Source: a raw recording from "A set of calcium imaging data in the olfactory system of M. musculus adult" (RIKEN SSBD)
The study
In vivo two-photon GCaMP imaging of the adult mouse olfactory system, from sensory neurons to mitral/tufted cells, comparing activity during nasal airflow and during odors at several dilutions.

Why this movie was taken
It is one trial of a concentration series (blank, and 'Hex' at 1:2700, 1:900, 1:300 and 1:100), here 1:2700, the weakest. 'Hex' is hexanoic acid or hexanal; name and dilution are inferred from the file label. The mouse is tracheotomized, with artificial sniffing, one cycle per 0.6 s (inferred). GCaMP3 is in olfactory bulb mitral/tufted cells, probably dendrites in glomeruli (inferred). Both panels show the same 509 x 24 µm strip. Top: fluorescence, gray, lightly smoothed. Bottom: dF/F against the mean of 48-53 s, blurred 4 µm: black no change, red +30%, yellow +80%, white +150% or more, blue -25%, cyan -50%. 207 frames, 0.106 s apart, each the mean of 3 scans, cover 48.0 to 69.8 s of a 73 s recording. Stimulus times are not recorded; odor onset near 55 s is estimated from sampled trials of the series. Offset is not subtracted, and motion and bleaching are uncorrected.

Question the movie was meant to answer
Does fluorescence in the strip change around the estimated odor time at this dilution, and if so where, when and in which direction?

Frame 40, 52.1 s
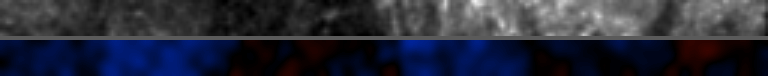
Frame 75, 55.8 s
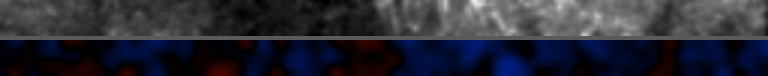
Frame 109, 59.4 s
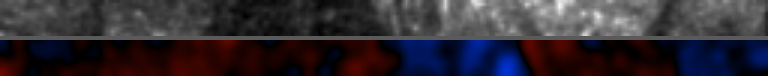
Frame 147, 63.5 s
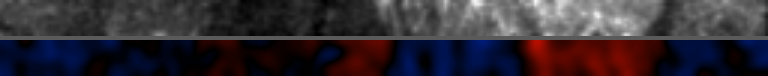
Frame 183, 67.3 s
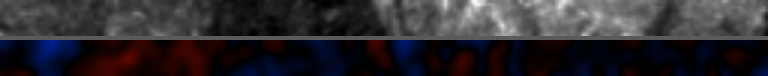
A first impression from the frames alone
The same gap process flares twice outside the odor period and is locally low during it. Seen: an elongated process brightens around 51.1-51.7 s, and the same shape brightens again at 66.0 s. The notes describe only the first event. A weaker increase occurs there at 54.8 s. Between about 58.6 and 63.5 s the same spot is at or below baseline while the gap around it is raised, and the process is hard to see in the fluorescence panel. Inference: one sparsely labelled dendrite may fire brief events spontaneously and be suppressed during odor. The alternative is that the process moves through the focal plane, which would matter for every small dF/F change here. The first flare lies inside the 48-53 s baseline and so exaggerates the later deficit.

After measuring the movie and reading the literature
One process's calcium flares pause during odor
In one living mouse's olfactory bulb, a single thin process lit up for about a second at irregular times in all five trials, but none of its 16 flares in the four odor trials fell within about five seconds of odor; one no-odor trial, which also had long quiet spells, is too little to prove that the odor caused the pause.

What cannot be settled comes first. There is one process, one mouse, one blank recorded earlier (file 12 against 18-21), and no stimulus trace, red reference or z-stack. Odor as the cause of the pause is therefore probable at best, and the mechanism is untested.

Seen: at 1:2700 a thin process in the dark gap flares three times, at 51.5, 54.7 and 66.0 s, each for about a second and by 73-88% on average, while its surround barely moves. During odor it is not darker than its quiet level (-1%); the displayed deficit comes mostly from a baseline inflated 24% by the first flare and from haze brightening around it.

Also seen: the process flares in all five movies. None of 16 flares in the four odor trials falls between 55.8 and 61 s, against about 3.8 expected; one of five does in the blank. A flare copied from the blank into the odor windows is detected 120 of 120 times, so the silence is not blindness.

How strong is it? Counting flares gives p = 0.011 for that fixed window, but 0.16 if the quiet window may lie anywhere, and 0.106 fixed when only the largest flares count. The variability of the trace is more convincing: four aligned windows at noise level occur in 0 of 2,000 shifts with free choice of window, and in 0.0015 for the three trials not used to find the process. Against this, the blank has an equally quiet five seconds from 60.4 s, 1:900 is nearly as quiet before odor, 1:100 stays fairly quiet after it, and one other patch of the strip also quiets (ratio 0.57).

Focus change is unlikely: a nearby spot, the process's position and neighbour sharpness hold at flares, and the difference image is a thin arc. Averaging three scans could not create second-long events, but the short excerpt leaves few seconds without odor for comparison.

Inferred: a tufted or mitral dendrite with spontaneous bursts that odor pauses. A peak near 55 s in four of five trials, the blank included, hints at an airflow or valve trigger, but its whole-trace p is 0.086.

Nearest opened paper: juxtaglomerular cells whose ongoing firing odor cuts by a median 88% (PMC3578271). Only the form here, discrete flares in one process, is left as new. The source paper could not be read.

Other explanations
1. Chance pause or slow change of state, about 25%: for, quiet gaps over 5 s in the blank, count p 0.16 after window correction; against, alignment of four quiet windows (SD scan 0 of 2,000; replicates 0.0015).
2. Event near 55 s followed by refractory silence, about 10%: for, peaks at 54.7-55.3 s in four of five trials, the blank included, with a sub-threshold bump in 1:100; window p = 0.0055 but whole-trace p = 0.086. Against, in the blank a flare follows 3.6 s later.
3. Axial motion, about 7%: for, thin process, no red channel, small changes elsewhere at flares; against, nearby spot, centroid and sharpness stable, difference image follows an arc, and motion would have to pause with odor.
4. Haze or shot noise hiding flares, under 3%: injected flares are recovered 120 of 120.
5. Projection, averaging or excerpting: one optical plane, no projection; averaging 3 scans (0.106 s) and light smoothing could blur but not create second-long events; dF/F blur and F0 were bypassed by using the gray panel. The excerpt (48-69.8 s of 73 s) gives only about 7 s before and 8 s after odor, so it can make a chance pause look odor-locked. Offset and clipping make percentages approximate.
6. Interneuron, astrocyte or centrifugal axon instead of M/T dendrite: not excluded.

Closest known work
PMC3578271 (opened in part), the nearest: juxtaglomerular cells in vivo; about 90% of odor-responsive cells fire without odor; INHIBITED cells confirmed by loose patch (7 of 7 tested), median 88% fall in rate, sometimes complete block. Same: ongoing activity reduced by odor. Differs: somata, organic dyes, continuous firing. Left as new: only the form, discrete one-second flares in a single process pausing in 4 of 4 odor trials.
PMC6597857 (opened in part): artificial inhalation, GCaMP6f in mitral/superficial tufted cells; odor suppression seen only when baseline activity is high. Differs: inhalation-linked, somata.
PMC3610170 (opened in part): sniff bursts raise glomerular MTC signal even in clean air; relevant to the blank's 55 s event.
PMC13116878 (opened in part): basal glomerular activity map partly driven by airflow; no single processes.
PMC4219419 (opened, no passages matched). PMC6620393 (abstract only): vasopressin tufted-like cells mainly inhibited by nerve stimulation, in slices.

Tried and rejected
Tonic suppression: process P25 changes little and inconsistently (0.136 to 0.127, 0.103 to 0.108, 0.122 to 0.118, 0.152 to 0.131); the ring-subtracted floor falls in odor trials but haze biases it. Event count as proof: rejected after window correction (p 0.16) and weak at higher thresholds. Specificity along the strip: same-shape masks give inside/outside SD ratios mostly 0.78-1.05, but one near x=470 gives 0.57, so the quieting is not unique; process 0.29, 0.45, 0.45, 0.30 in odor, 1.41 in blank. Independence from glomeruli: high-pass correlations are small except in the blank (0.56 gap right of the process, 0.52 bright glomerulus), so some flares may share drive with a glomerulus. Sniff locking: 1.69 Hz band is 378-1023 times noise in the bright glomerulus, only 4-15 in the process. Graded dose effect: not seen.

